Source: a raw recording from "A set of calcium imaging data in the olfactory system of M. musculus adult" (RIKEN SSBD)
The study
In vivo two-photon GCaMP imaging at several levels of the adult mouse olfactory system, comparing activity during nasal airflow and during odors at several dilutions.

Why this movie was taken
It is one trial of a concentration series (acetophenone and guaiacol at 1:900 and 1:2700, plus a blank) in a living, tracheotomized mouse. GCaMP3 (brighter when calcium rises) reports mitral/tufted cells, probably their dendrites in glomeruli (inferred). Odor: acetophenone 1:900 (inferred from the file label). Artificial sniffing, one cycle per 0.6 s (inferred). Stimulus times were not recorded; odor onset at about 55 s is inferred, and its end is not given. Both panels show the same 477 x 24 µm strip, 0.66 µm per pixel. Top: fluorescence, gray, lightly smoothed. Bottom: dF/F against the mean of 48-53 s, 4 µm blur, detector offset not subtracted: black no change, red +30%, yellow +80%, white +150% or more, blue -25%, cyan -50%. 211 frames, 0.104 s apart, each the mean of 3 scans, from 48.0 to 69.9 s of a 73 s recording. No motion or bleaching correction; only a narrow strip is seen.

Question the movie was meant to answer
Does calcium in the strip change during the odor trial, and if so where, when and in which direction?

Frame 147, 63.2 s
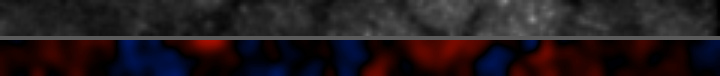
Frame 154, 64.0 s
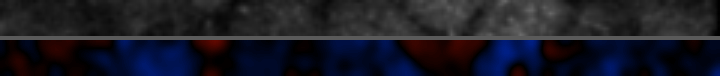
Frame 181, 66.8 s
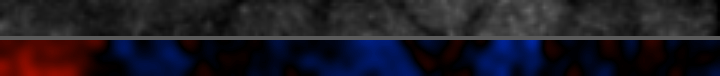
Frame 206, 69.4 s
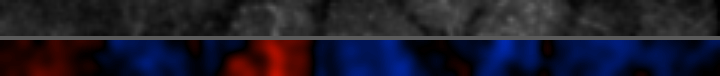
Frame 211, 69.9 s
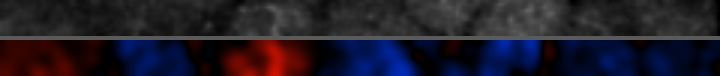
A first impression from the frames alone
One odor responder reactivates alone many seconds after its response ended. Seen: the second zone rests near reference after the odor response, then climbs from about 69.0 s to about 12-13% overall and 20-25% along a curved process. It holds this through a sniff cycle while the other responders stay at or below reference. The earlier notes report an earlier, larger rise of the same zone in the weaker acetophenone trial and none in the blank. Inference: a delayed after-response set by this glomerulus, perhaps release from inhibition that lasts longer after stronger odor, or resumed bursting of external tufted cells. It ignores the airflow rhythm, so sensory drive is a weaker explanation.

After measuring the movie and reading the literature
Glomerulus wakes again seconds after acetophenone ends
In both acetophenone trials seen from one mouse, one odor-responsive unit of the olfactory bulb fell quiet and then brightened again about 5-7 seconds after the odor seems to have ended, at first mostly along one thin branch-like structure.

Acetophenone at 1:900 strongly excited the second glomerulus-like zone. It fell quiet and, in the last two seconds, brightened again. I confirm this: 5% below baseline at 65-67 s, +25.7% at 69-70 s, baseline SD 3.6%. Structure around it did not move or change focus. The same zone did so after acetophenone 1:2700, from about 65.7 s, reaching +122%. That makes 2 of 2 acetophenone trials and 0 of 1 blank. Two guaiacol trials show nothing similar but are weak controls, because the zone was still decaying.

What cannot be tested comes first. There are no repeats of a dose, no stimulus times and no cell labels, and the recording stops mid-event. Odor as the cause, and any mechanism, therefore remain inference from two events in one glomerulus of one mouse.

The most informative feature is spatial. In 1:900 the rise sits mainly on one curved process (+51%, interior +15%). Its map matches the early 1:2700 event (r about 0.9) better than the odor response (r about 0.5). At matched brightness the process gains 1.4-3.3 times as much as the rest during late events, but only 0.65-0.94 times during odor onset and decay. In 1:2700 the ratio falls from about 2.2 to 1.4, as if the whole glomerulus joins; 1:900 ends without showing this. The process dominates early rather than clearly leading in time.

Several measurements cut against the first reading. The 1:2700 rise begins locked to sniffs (r=0.82), although the 1:900 rise does not. The far-left zone is raised too, in rhythm. Before odor this zone was unusually quiet in both acetophenone trials, 0.67-0.70 of zone 4 against 0.96-1.10 in the other three. Zone-wide, the blank drifts by as much as the 1:900 rise and has one process-biased rise, though smaller (0.24 against 0.49 and 0.95).

The quiet baseline points to known physiology. Mitral cells of anesthetized rats alternate between silence and long bursts, and odor during silence often triggers a burst, erratically (PMC4254087). I favor this at about 55%, although that paper describes no gap. A spontaneous switch is the main rival, about 30%. Release from inhibition or external tufted bursting may contribute and is untested.

Long post-odor activity in glomeruli is known, mostly as an inversion of the odor response (PMC13066794). Re-excitation of an odor-activated glomerulus after a gap, dominated by one process, was not in the papers I opened. The dose-delay relation rests on one pair of trials. The source paper could not be read.

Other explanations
1. Spontaneous quiet-to-active switch unrelated to odor (about 30%). For: only two events; the zone's level varies between trials; zone-wide the blank rises 0.21 z4-units in 2 s, equal to 1:900's 0.21, and Gua900 pre-odor rises 0.31. Against: 1:2700 rises 0.58 in 2 s; the process rises 0.49 and 0.95 in the two acetophenone trials against at most 0.32 pre-odor anywhere or 0.24 in blank; process excess over rest is 0.36 and 0.39 against at most 0.15 in 1 blank and 5 pre-odor periods. If file numbers are trial order (inferred), the zone was quiet again at the start of trial 4, against a one-way drift.
2. Release from lateral or feedback inhibition alone (about 10%; may coexist). For: from 65 s on z3 is 14-21% and z5 6-11% below baseline and z3 loses its sniff rhythm. Against: z3 and z5 stay low while zone 2 rises.
3. Residual odor or renewed sensory drive (about 4%). For: sniff-locked start in 1:2700; zone 0 raised and sniff-locked. Against: zone 2 first fell below baseline, the other strong responders do not return, and the map differs from odor onset (r 0.39-0.56).
4. Artefact (about 1%). Motion, focus, light: unchanged structure outside the zone (r 0.96-0.99), drift <=0.3 px. Three-scan averaging and smoothing can blur time and space but cannot create a multi-second rise in one zone. The strip and the cut at 69.9 s hide where the process goes and how the event ends; the detector offset alters percent sizes, but absolute process/rest slopes agree.

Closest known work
Nearest: PMC4254087 (opened). Anesthetized rat mitral cells alternate between long silence and long bursts, asynchronous even in adjacent cells; odor in the silent state often triggers a long burst, erratically. Same: quiet baseline, strong response, later activity of variable size. Differs: single-unit spikes; the burst follows odor activity with no 5-7 s gap described; no view inside a glomerulus.
PMC13066794 (opened): mitral/tufted glomerular calcium imaging in mice, 5 s odors including acetophenone; odor-specific OFF activity up to about 50 s, ON responders suppressed, suppressed glomeruli rebound. Same: long post-odor dynamics, suppressed ON responders. Differs: here an ON responder is re-excited; they used fixed concentrations and whole-glomerulus signals.
PMC5890244 (opened at passages): sister mitral/tufted cells of one glomerulus respond diversely; analysis limited to early responses.
PMC6597857 (opened at passages): artificial inhalation; some mitral responses outlast sensory input, on the scale of one inhalation.
PMC3578271 (not opened; abstract): juxtaglomerular neurons code odor onset and offset.
Left as new: re-excitation of an ON responder after a quiet gap, dominated early by one process (2 events).

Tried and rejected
Focus, drift, saturation and duplicate frames: rejected. Brighter or more responsive process: rejected, process and rest respond alike to odor (511/507% and 484/485%). Indicator saturation equalizing the odor map: rejected by brightness matching. Equal events elsewhere: the column scan found none in the blank, while finding the 1:2700 event and the guaiacol decays; the rise detector also found the smaller spontaneous rises in blank and Gua900. Narrowed: 'starts on the process and spreads' to 'process dominates early', with spread seen in 1 of 2. A first sniff-locking script failed on an empty slice and was rerun. Absolute gray levels differ between movies by display contrast (zone 5 baseline 0.21-0.53), so zone ratios were used.

